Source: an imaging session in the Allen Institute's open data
# What inhibitory cells in visual cortex do when a mouse quits its task and sprints

For 42.5 minutes this mouse watched flashing pictures and licked for water when the picture changed. She caught 18 of the last 20 changes in that stretch. Then she stopped, and reported none of the remaining 97. Within four minutes her steady running had turned into a cycle of sprints and complete rests. A typical sprint lasted 6.5 seconds and reached 69 cm/s, and one began about every 15 seconds. She kept this up through the remaining flashes, five minutes of grey screen and most of a film.

This gave an unplanned experiment on 401 inhibitory neurons in her primary visual cortex. They saw the same pictures with and without a task, and went through nearly the same sprint in front of three different screens. A sprint that excited four fifths of the cells during the flashes had little net effect on grey, where many were already active. The cells also went on signalling changed and missing pictures after the mouse had left the task.

## The circuit and the experiment

Other work divides cortical inhibitory neurons into a few families. Parvalbumin (PV) cells inhibit the cell bodies of excitatory neurons, and somatostatin (SST) cells mostly inhibit their dendrites. VIP cells, named for a peptide they make, inhibit SST cells and are inhibited by them in turn. Lamp5 cells, common near the surface, and the rarer Sncg cells complete the set. Vision and brain state act differently on each family, and even on subtypes within one (Bugeon et al., 2022, Nature).

In this four-month-old female, the calcium indicator jGCaMP8s was targeted to all inhibitory families. Eight planes were imaged together, from 35 to 310 µm deep, about 11 times a second. They span roughly layer 1 to the bottom of layer 2/3. The recording does not show which family a cell belongs to, so every family name attached to a cell below is a guess.

The task was the Allen Institute's standard one, at the stage that uses the eight familiar training photographs. A picture appeared for a quarter of a second every three quarters of a second, with grey in between, and repeated until another replaced it. About 4% of flashes were omitted. Five minutes of grey came before and after the hour of flashes, followed by ten showings of a 30-second film. While working, the mouse reported 122 of 170 changes and licked at 9% of ordinary repeats.

Activity is given as fluorescence above a cell's baseline, in percent. Differences are in percentage points, and ± marks the standard error across events.

## 1. Three groups of cells take turns in each flash cycle

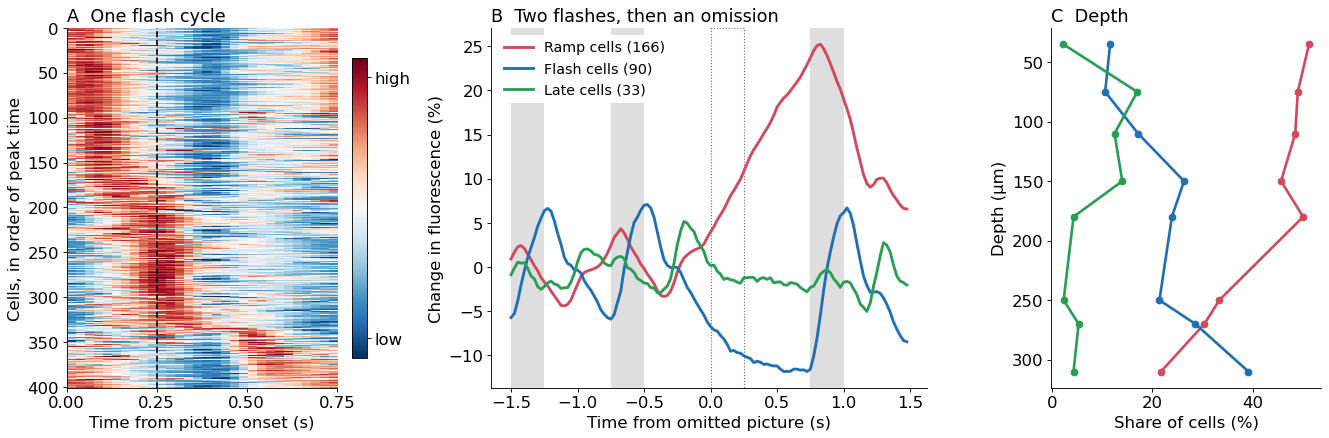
Almost every cell, 394 of 401, followed the rhythm of the flashes, but they peaked in three waves (panel A, where the dashed line marks the end of the picture). The order was repeatable: 80% of cells peaked within 50 ms of the same moment in two separate sets of flashes.

The 166 "ramp cells", 41% of the population, are those that climbed when a picture was omitted (panel B, where grey bars are pictures). They also climbed during each ordinary gap. They peaked about 60 ms after the next picture appeared and then fell, reaching their lowest point at 390 ms.

The 90 "flash cells", or 22%, are those that did the reverse, rising at a picture and sinking when it was omitted. They began to rise within about 50 ms of picture onset and peaked at 260 ms.

The 33 "late cells", or 8%, peaked at 540 ms, nearly 300 ms after the picture had gone. In the working mouse their rise was 5.5 points after a real picture and absent after an omitted one. It therefore looks like a delayed response to the picture's end, perhaps a rebound from inhibition. The working mouse braked slightly at each flash, but braking does not explain this wave, which was still 3.6 points when she stood motionless. The remaining 112 cells fitted none of these descriptions, although about half peaked in the flash cells' wave.

The mixture changed with depth (panel C). Ramp cells made up about half of every plane down to 180 µm, and only 22% at 310 µm. Flash cells rose from 12% at the top to 39% at the bottom. Of the late cells, 24 lay between 75 and 150 µm.

Identified VIP cells are known to ramp between familiar pictures and through omissions (Garrett et al., 2020, eLife), so many ramp cells are probably VIP cells. Their abundance at 35 µm suggests that layer 1 types join in. Flash cells are probably a mix of SST and PV cells, driven by the excitatory neurons that answer each picture.

## 2. Running sustains the flash-cell group only when there is something to see

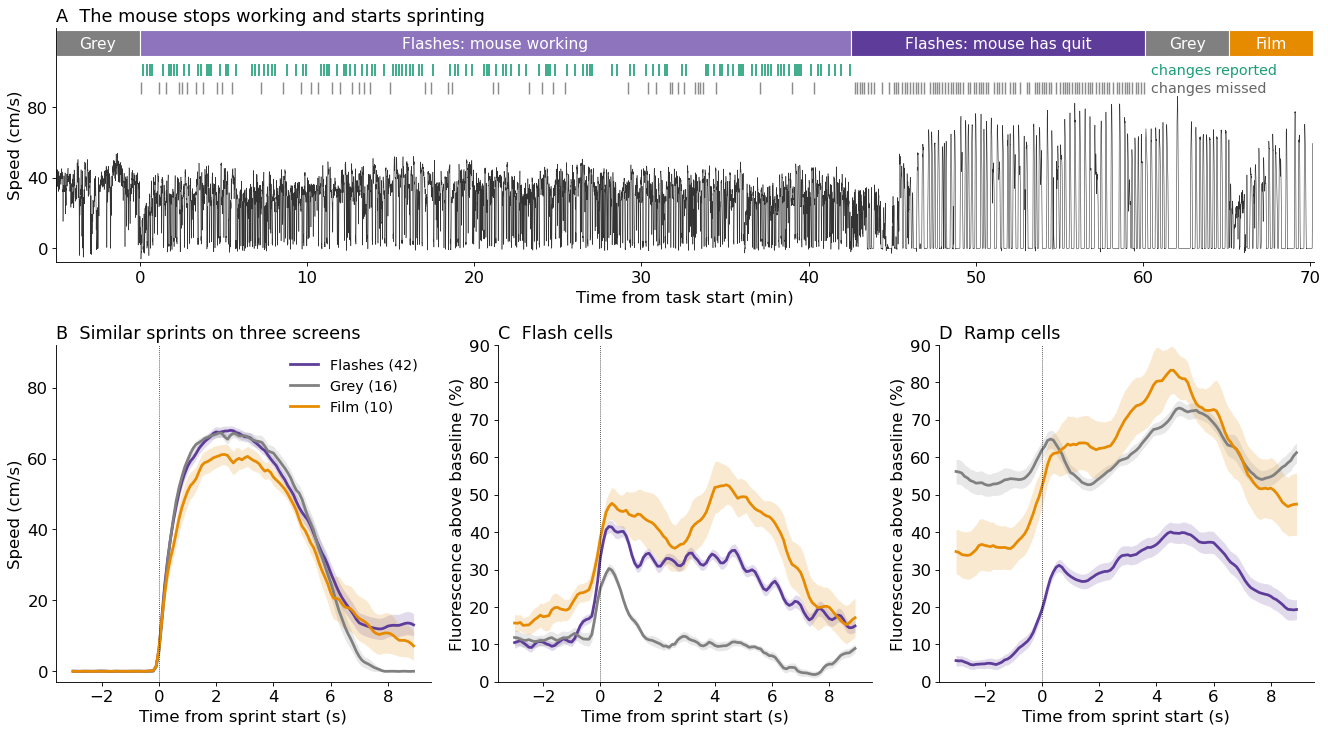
The sprints after quitting (panel A) were very alike. Mid-sprint speed, from 1.5 to 4.5 seconds after the start, averaged 64 cm/s during the flashes, 64 cm/s on grey and 58 cm/s during the film (panel B). The cells responded in two phases.

The first phase was a burst at the start, and it appeared on every screen. It averaged 23 points during flashes and 13 on grey. It was under way 0.2 to 0.35 seconds before the running disc moved and was half complete by that moment. This suggests a signal from within the brain that accompanies the launch of a movement, although an unseen shift of posture could also come that early.

The second phase depended on the screen. During flashes, the average cell was 22 ± 2 points above rest in mid-sprint, with 324 cells reliably excited and 31 suppressed. On grey the average was only 3 ± 2 points. The cells had split, with 140 excited and 110 suppressed. Sixty-two cells that running excited during the flashes were suppressed by it on grey, and none switched the other way. During the film the average returned to 27 ± 5 points.

Much of that contrast lay in the starting level. The average cell rested at 9% under flashes and 33% on grey, and reached 31% and 36% in mid-sprint. Flash cells give a cleaner case (panel C), because they rested at nearly the same level on both screens, 11% and 12%. Running added 22 points under flashes, 24 under the film, and nothing on average on grey, where about a third rose and a third fell. Ramp cells depended less completely on the screen (panel D). On grey they started high and climbed again late in the sprint, gaining 19 points by the fifth second.

Brain movement is a poor explanation, since equal sprints should shake the tissue equally whatever the screen shows. Fatigue and drift are also unlikely, as the effect was strong in the last flashes, shrank on grey and returned with the film. It also held whether the glow of surrounding fibres was left in or fully subtracted.

The likely mechanism is that running amplifies visual drive to the flash cells, and a blank screen leaves little to amplify. Running is known to enlarge SST responses to large stimuli, and on grey to suppress most superficial PV cells (Dipoppa et al., 2018, Neuron). Yet that study found most SST cells excited by running on grey. Another found that interneurons responded to running alike on grey and on gratings, and differently only in darkness (Pakan et al., 2016, eLife). Here grey was enough to make the difference. The unusual speed of the sprints, or the preceding hour of flashes, could be why.

## 3. The omission ramp looks like the start of a return to the grey-screen level

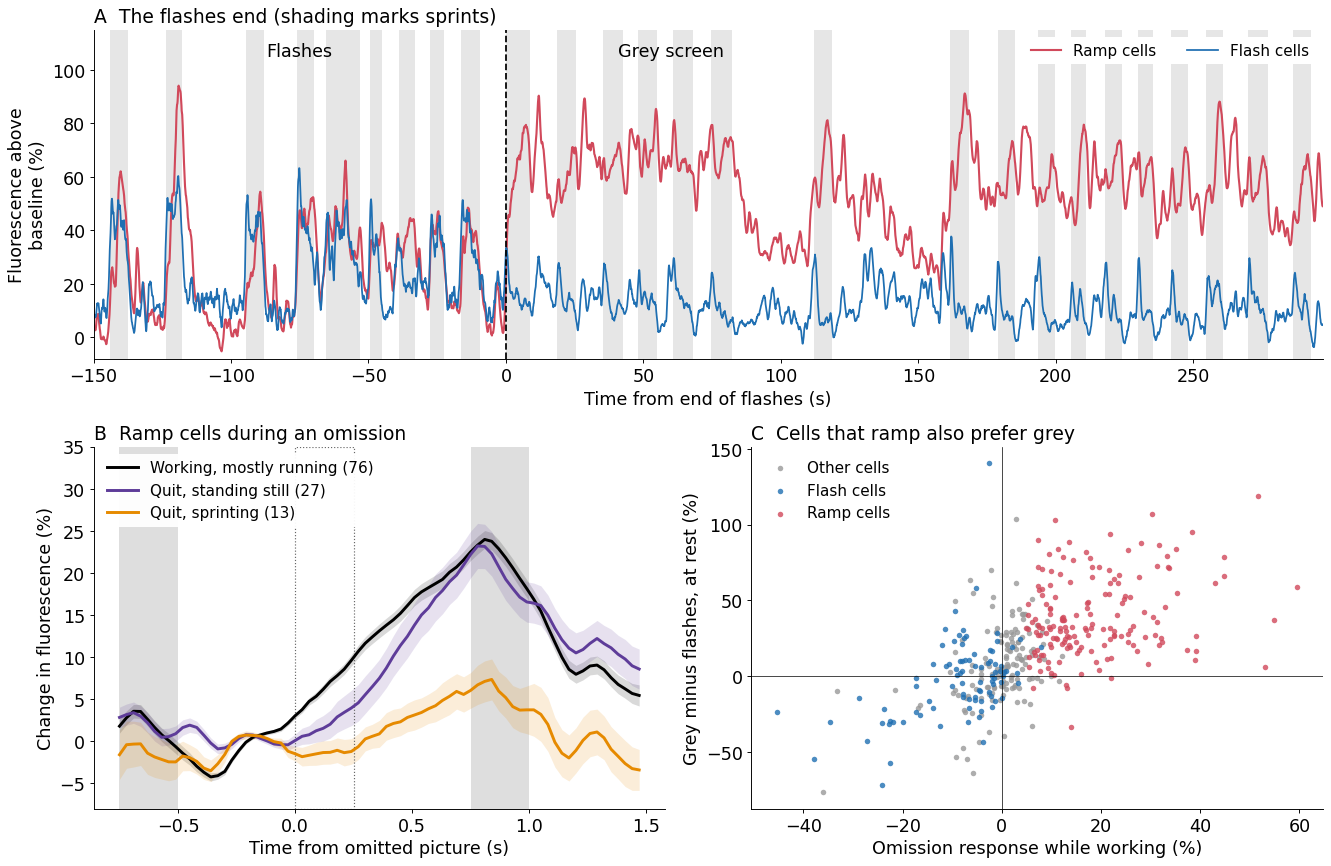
A cell that climbs when a picture fails to appear could be signalling a broken expectation. It could also simply be recovering from suppression. The end of the task helps to separate these ideas, because it amounts to an omission that lasts five minutes.

When the flashes ended, the ramp cells rose and stayed up (panel A). With the mouse at rest they averaged 12% during the last five minutes of flashes and 51% on grey, and 97% of them were higher on grey. They sagged to about 33% during two long rests, but still averaged 52% between sprints at the end of the grey period. A surprise signal should have faded by then.

The same preference was present before the first flash of the day. With the mouse running, ramp cells averaged 49% late in the opening grey period and 10% early in the task, though 26% over the whole working period. Slow drift cannot easily produce both a step down at the start and a step up at the end. Across all cells, the omission response predicted the preference for grey, with a rank correlation of 0.64 (panel C). Among ramp cells alone the link was weak, at 0.19.

The simplest reading is that the flashes hold these cells down, and each gap lets them recover part of the way. This fits the finding that high-contrast stimuli suppress VIP cells and drive SST cells (Millman et al., 2020, eLife). The smooth climb need not mean steadily accelerating firing, because calcium also accumulates while a cell fires at a constant rate.

## 4. The ramp survives quitting, but at rest it starts later and spreads

In the working mouse, an omission lifted ramp cells 19 ± 1 points above their level in the preceding gap. After she had quit, and while she stood still, it lifted them 17 ± 3 points (panel B above). Ordinary flashes in that state gave no such rise. The ramp therefore needs neither task performance nor running.

It did start later. The small climb before each ordinary flash measured 6.3 points during work, 4.0 during sprints and only 0.9 at rest. Arousal may speed the cells' escape from suppression, so that in a resting mouse the usual half-second gap is too short for it to show.

At rest the ramp also spread to other cells. Those outside the ramp and flash groups, which on average ignored omissions during work, now rose by 11 points. The depth gradient vanished, with every plane gaining 8 to 14 points. The pattern across cells correlated only about 0.4 with the working pattern, although two halves of the resting omissions agreed at 0.85. Being an "omission cell" thus depends partly on the animal's state.

During sprints, however, the omission response was only 4 ± 2 points. Running had already raised the ramp cells, but during work they still gained 14 points from a similarly high start. Either sprinting or quitting may weaken the ramp in a running mouse. With only 13 such omissions, this is tentative.

## 5. Flash cells signal a change that the mouse never reports

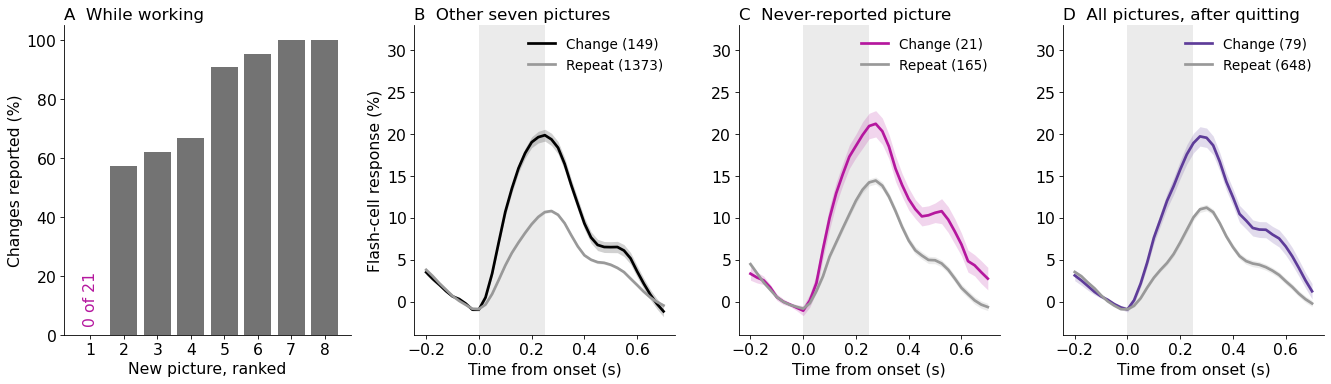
Even while working, the mouse ignored one photograph. She reported none of 21 changes to it, against 122 of 149 changes to the other seven (panel A). The failure ran in one direction, since she caught 19 of 21 changes away from that picture.

Her inhibitory cells did register its arrival. From 100 to 300 ms after onset, flash cells were up 16 points when it was new and 10 when it was a repeat (panel C). For the other pictures the values were 16 and 7.5 (panel B). The pattern of rises across all cells identified the ignored picture on 20 of its 21 arrivals.

The change signal also outlasted her interest in the task. A new picture evoked 2.0 times the repeat response during work and 2.2 times after quitting (panel D), a blend of 1.6 during sprints and 3.0 at rest. The extra response was gone by the second flash.

Adaptation is the likely source. Inputs that carry a repeated picture weaken, and a new picture arrives through fresher ones. That would work with or without a task.

Some evidence does link the signal to behaviour. Averaged over all cells, the extra response to a change was smallest for the ignored picture, 2.7 points against 5.4. Across the eight pictures it tracked her success, with a rank correlation of 0.89. But she braked before licking, which could itself shape the response. With responses taken after she quit, the correlation was 0.54, inconclusive for eight pictures. A weaker signal may have contributed to her failure, but the change did reach this cortex.

## 6. Most inhibitory cells go quiet during drinking

After a correct lick the mouse stopped to drink. Between 0.75 and 2.25 seconds after the change, 323 of the 401 cells were reliably below their earlier level, and the average cell lost 15 points. Flash cells' response to a picture shrank from 9.5 to 3.7 points. After missed changes, when she kept running, the average cell lost less than 2 points.

This could pass for a reward signal, but the unrewarded ends of sprints produced a similar drop, 17 points. The cells most excited by sprinting also tended to fall furthest during drinking (correlation 0.57). Much of the quiet probably reflects the loss of running-related drive.

A minority of 34 cells rose during drinking, and 26 of them lay in the top three planes. They rose about as much after unrewarded licks and peaked as she set off again, so they probably follow movement rather than reward.

## 7. Picture preferences are widespread and fairly stable

Inhibitory cells are often described as broadly tuned, yet 375 of the 401 distinguished reliably among the pictures in their average level over the flash cycle. Only about half did so in their brief rise at each flash. The 375 included 93% of the ramp cells, which averaged 37% during repeats of two of the photographs and 19 to 27% during the other six. Favourites were widely shared, with three pictures taking first place in 72% of cells.

Between the two halves of the working period, the median cell's profile across the eight pictures correlated at 0.84. The same picture stayed first in 64% of cells, where the shared favourites alone would give about 20%. After quitting, the figures were 0.69 and 52%. Population patterns from the working period identified the repeating picture on about 99% of later flashes during sprints, and on 80% at rest. Chance is one in eight. The code was therefore disturbed more by standing still than by leaving the task.

These preferences probably reflect which excitatory neurons feed each cell. Because the cells all view one small part of the screen, local contrast or brightness could explain the shared favourites.

## 8. Ramp cells and flash cells are not a simple seesaw

Their alternation suggests two groups that inhibit each other, as VIP and SST cells do. But from one repeat of a picture to the next, the groups' fluctuations were positively correlated, at 0.38 allowing for running speed, or 0.2 with the surrounding glow fully subtracted. About a fifth of flash cells did consistently move against the ramp cells. These sank furthest during omissions, by 20 points, and may be SST cells.

The film raised both groups at once. During its first showing, ramp cells went from 55% to 96% and flash cells from 10% to 54%, and the rise was similar counting only moments of running. By the tenth showing the groups had fallen to 44% and 30%, but she was now mostly resting. While she ran, only the ramp cells had declined, to about 70%.

So visual input as such does not silence ramp cells. Familiar flashed pictures suppressed them, whereas a moving scene at first excited them. VIP cells are known to be driven by novel pictures and suppressed by familiar ones (Garrett et al., 2020). Novelty may be the cause here too, though the film may not have been new to her and was probably arousing.

## How far this goes

These measurements come from one mouse on one day. She quit only once, so loss of interest is entangled with time, satiety and a new way of running. No pupil measurement was available to track arousal, and excitatory neurons were not recorded. The tissue drifted by 3 to 10 µm in depth, which makes slow changes in a cell's overall level less trustworthy than its responses to events.

The session shows that the effect of running on these cells depends on the screen, that cells which ramp during omissions also prefer a blank screen, and that change and omission signals persist without task performance. The family identities and the proposed mechanisms remain guesses. If those guesses are right, the screen largely decides which inhibitory cells are active, and movement or arousal decides how strongly they respond and how soon they recover.

